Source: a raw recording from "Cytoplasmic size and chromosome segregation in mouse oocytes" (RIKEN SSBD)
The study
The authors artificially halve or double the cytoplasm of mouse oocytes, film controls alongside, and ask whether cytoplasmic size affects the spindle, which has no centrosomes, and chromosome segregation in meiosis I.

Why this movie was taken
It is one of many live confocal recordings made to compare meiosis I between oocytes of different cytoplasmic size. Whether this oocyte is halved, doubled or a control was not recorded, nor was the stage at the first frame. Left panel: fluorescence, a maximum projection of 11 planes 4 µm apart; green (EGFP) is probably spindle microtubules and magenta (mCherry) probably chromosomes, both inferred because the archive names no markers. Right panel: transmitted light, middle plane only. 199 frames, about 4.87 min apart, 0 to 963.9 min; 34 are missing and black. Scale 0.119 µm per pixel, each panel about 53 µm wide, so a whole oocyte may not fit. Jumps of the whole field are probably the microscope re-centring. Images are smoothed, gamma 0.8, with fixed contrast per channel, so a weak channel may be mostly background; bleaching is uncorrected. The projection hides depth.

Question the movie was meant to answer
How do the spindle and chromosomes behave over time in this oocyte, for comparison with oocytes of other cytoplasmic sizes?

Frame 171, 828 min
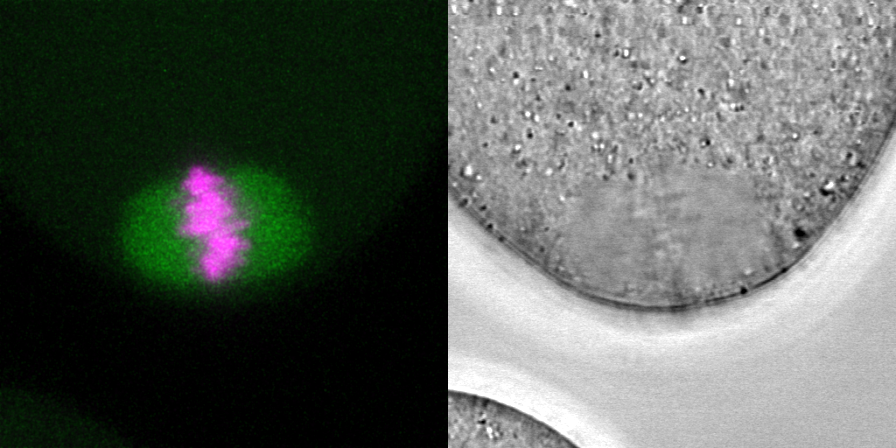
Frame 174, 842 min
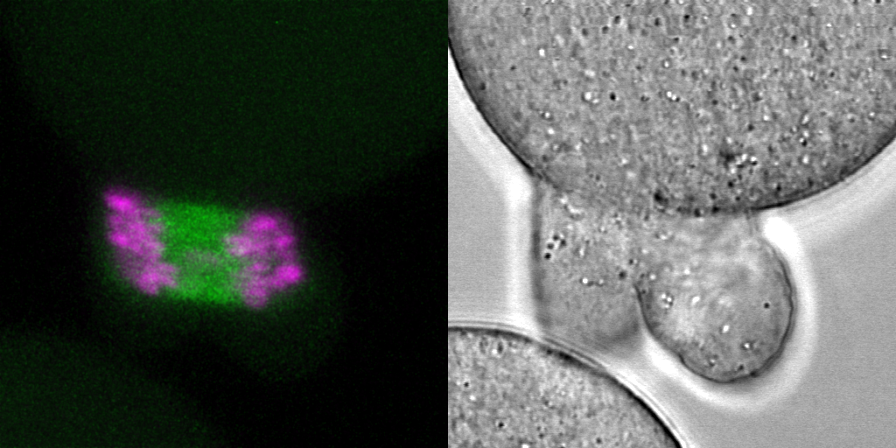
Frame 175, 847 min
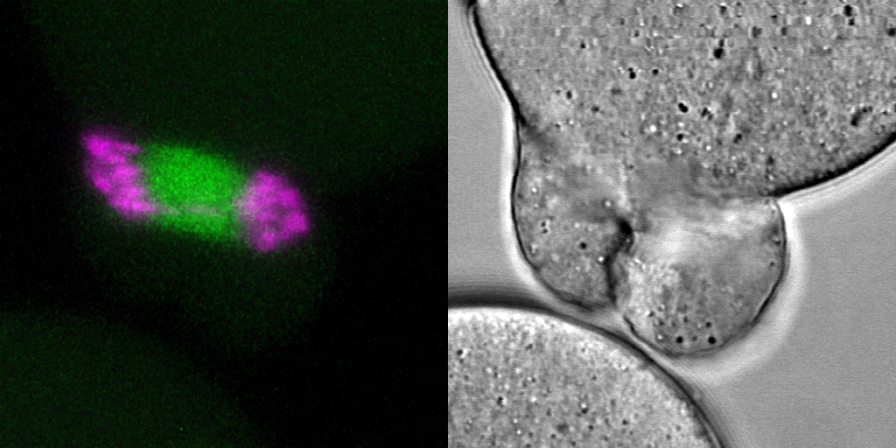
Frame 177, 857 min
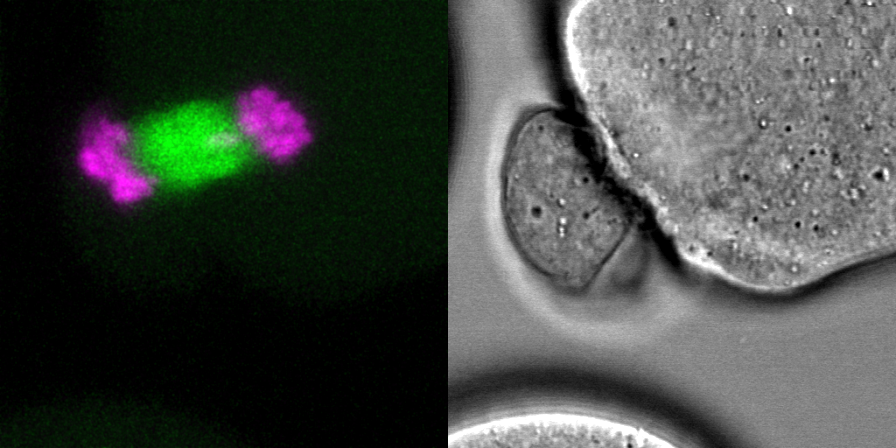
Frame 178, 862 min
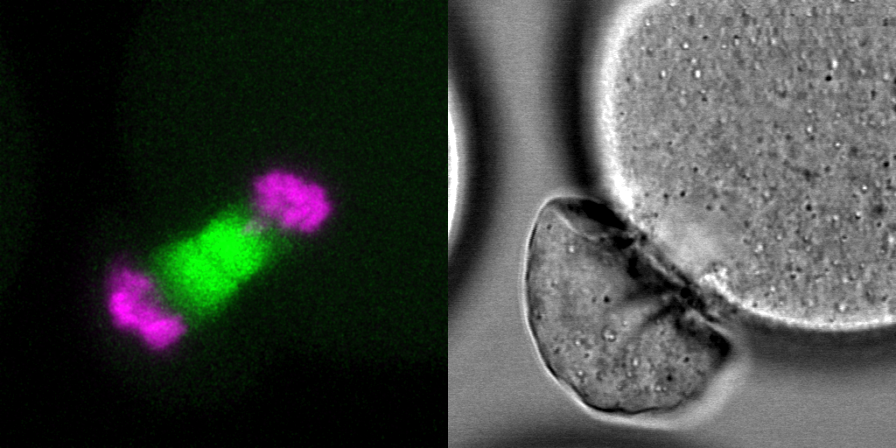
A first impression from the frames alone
Both homologue sets enter cortical lobes in meiosis I, then one lobe collapses as the spindle turns. Seen: the spindle lies along the cortex at 828 min. By 842-847 min two rounded lobes with a cleft stand outside the oocyte outline, one by each homologue set. By 857 min one lobe is a shallow bulge and by 862 min it is gone, while the other becomes the polar body and the axis crosses the new boundary. Known: a migrated meiosis I spindle usually presents one set to the cortex, whereas twin protrusions with rotation are described for anaphase II (PMC8448345). Inference: meiosis I can also use symmetry breaking between two competing cortical domains, perhaps as a rescue after a spindle fails to orient before anaphase. What selects the winning lobe is unexplained.

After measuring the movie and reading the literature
Twin bulges, one resorbed, in meiosis I
In one mouse egg cell of four examined, the first meiotic division began with the spindle lying flat under the surface, two bulges rose beside the two chromosome sets, and within about 25 minutes the spindle turned, one bulge became the polar body and the other sank back, as is already described for the second meiotic division.

What could not be tested comes first: there are no z planes, actin or myosin images or perturbations, and no perpendicular-start oocyte among the four movies. Cause and mechanism are therefore inference.

In the main oocyte the meiosis I spindle lay flat beneath the cortex when anaphase began (85° from the radial direction at 828 min). Within one frame a shared bulge with a notch at the midzone appeared, and by 837-847 min there were two rounded lobes separated by a cleft, one beside each homologue set. Against a circle fitted to the main body both sets lay outside, clearly at 842 min (about 4 to 6 µm at three thresholds), marginally before and after. They sat at the lobe bases; the distal parts held no chromosomes, so 'enter the lobes' is too strong.

The symmetry then broke. At 852 min the right set was already back within the body while its lobe still stood out. The lobe was a shallow bulge at 857 min and gone at 862 min, when the axis was 7-8° from radial. The left lobe became the polar body. About 50° of the turn is spindle movement in the image; the rest is movement of the cell body. The lobes are seen both in single-plane transmitted light and in the green 11-plane projection, so simple defocus is unlikely, but the projection cannot give depth.

The other movies agree only in part. Two more oocytes began anaphase I tangentially (83-89°), making 3 of 4, and raised an extra protrusion, but it stayed as a chromosome-free vesicle; in them both sets were never outside the outline. The fourth, zona intact, began obliquely and made a two-lobed protrusion that became one polar body. The whole sequence, with resorption, is thus clear in 1 of 4.

It matches what is published for anaphase II, where midzone invagination and cortical pull by chromosomes make twin protrusions unstable and one collapses (PMC8448345). For meiosis I, a non-perpendicular class that still divides asymmetrically after one pole anchors is reported, and a parallel spindle rotating after anaphase is cited from Elbaz 2010, which I could not open (PMC6168559). What remains new is one clear meiosis I example and the variable fate of the extra protrusion. 'Rescue' is not supported: all four began tangential or oblique, which may reflect small size or manipulation. The Cdc42 route is reported dispensable for the first polar body (PMC3690527). The source abstract does not mention this; its full text was not available.

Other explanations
(1) Second lobe only left focus by rolling: about 8%. Against: the 11-plane green projection also loses it, via a broad bulge continuous with the oocyte, and set positions relative to the body change. For: roughly 40° of the turn is body movement, and a lobe could project over the body. (2) Right lobe partly incorporated into the polar body, which at 862 min is larger and creased: about 15%. Against: at 857 min the right bulge is continuous with the oocyte and separated from the left lobe by the notch. (3) Generic blebbing in zona-free, manipulated oocytes: about 15%. For: chromosome-free vesicles in L23 and L25. Against: in L12 the lobes flank the midzone, one beside each set, in the first anaphase frames. (4) Projection: a set was only over or under the extruded region: about 10%. Against: at 842 min the spindle lies outside the fitted body. (5) Spliced or repeated frames: rejected; the sequence is continuous.

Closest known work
Nearest: PMC8448345 (opened): mouse anaphase II; parallel spindle, midzone invagination, two protrusions over the two DNA clusters, rotation, one collapses, winner stochastic. Same sequence; differs in division (II, not I) and has 3D and molecular data. PMC6168559 (opened): mouse meiosis I; most spindles perpendicular at anaphase but a non-perpendicular class exists; early furrowing only at the near cortex, mean midzone-cortex distance 7.1 µm; if one pole anchors, protrusion still gives extreme asymmetry (n = 13, Fig. 8f). It cites Elbaz et al. 2010 for a parallel meiosis I spindle that rotates 90° after anaphase. Differs: passages read do not describe two lobes with one resorbed. Elbaz et al. 2010, Endocrinology: not opened (searched, a check, not available); known only through that citation and could contain the observation. PMC3179692 (opened): meiosis II cap protrusion and unilateral furrow rotate the spindle. PMC3690527 (opened): two Cdc42-GTP protrusions in anaphase II; Cdc42 dispensable for the first polar body. PMC7341875 (opened): no match for parallel, rotation or twin protrusions. Left as new: one clear meiosis I example of twin lobes with one resorbed, and a variable fate of the extra protrusion.

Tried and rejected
Measurements against the reading: both sets never outside the outline in L25, L23 or L9; +1 µm at frame 173 is marginal; extra protrusion not resorbed in L23 and L25. Unusable: circle fits at 162-171 and 176-177 (R 24-33 and 24-28 µm; a first fit at 176 swallowed the lobes); L25 frames 108 and 110 (neighbour cell joined); k-means in L23 frames 105 and 107; L25 f114 fit (R 38.6 µm). Chromosome spread over time is contaminated by neighbours and only located anaphase. The neighbour oocyte in L25 (frames 83-86) shows several folds but leaves the field; not scored. Size class could not be assigned from partial outlines. Projection, averaging, excerpting: the maximum projection can misplace a set in depth, so 'inside a lobe' is not shown; it cannot make the two lobes, which are also in single-plane transmitted light; smoothing blurs outlines by less than the lobe size; no key frame is missing.

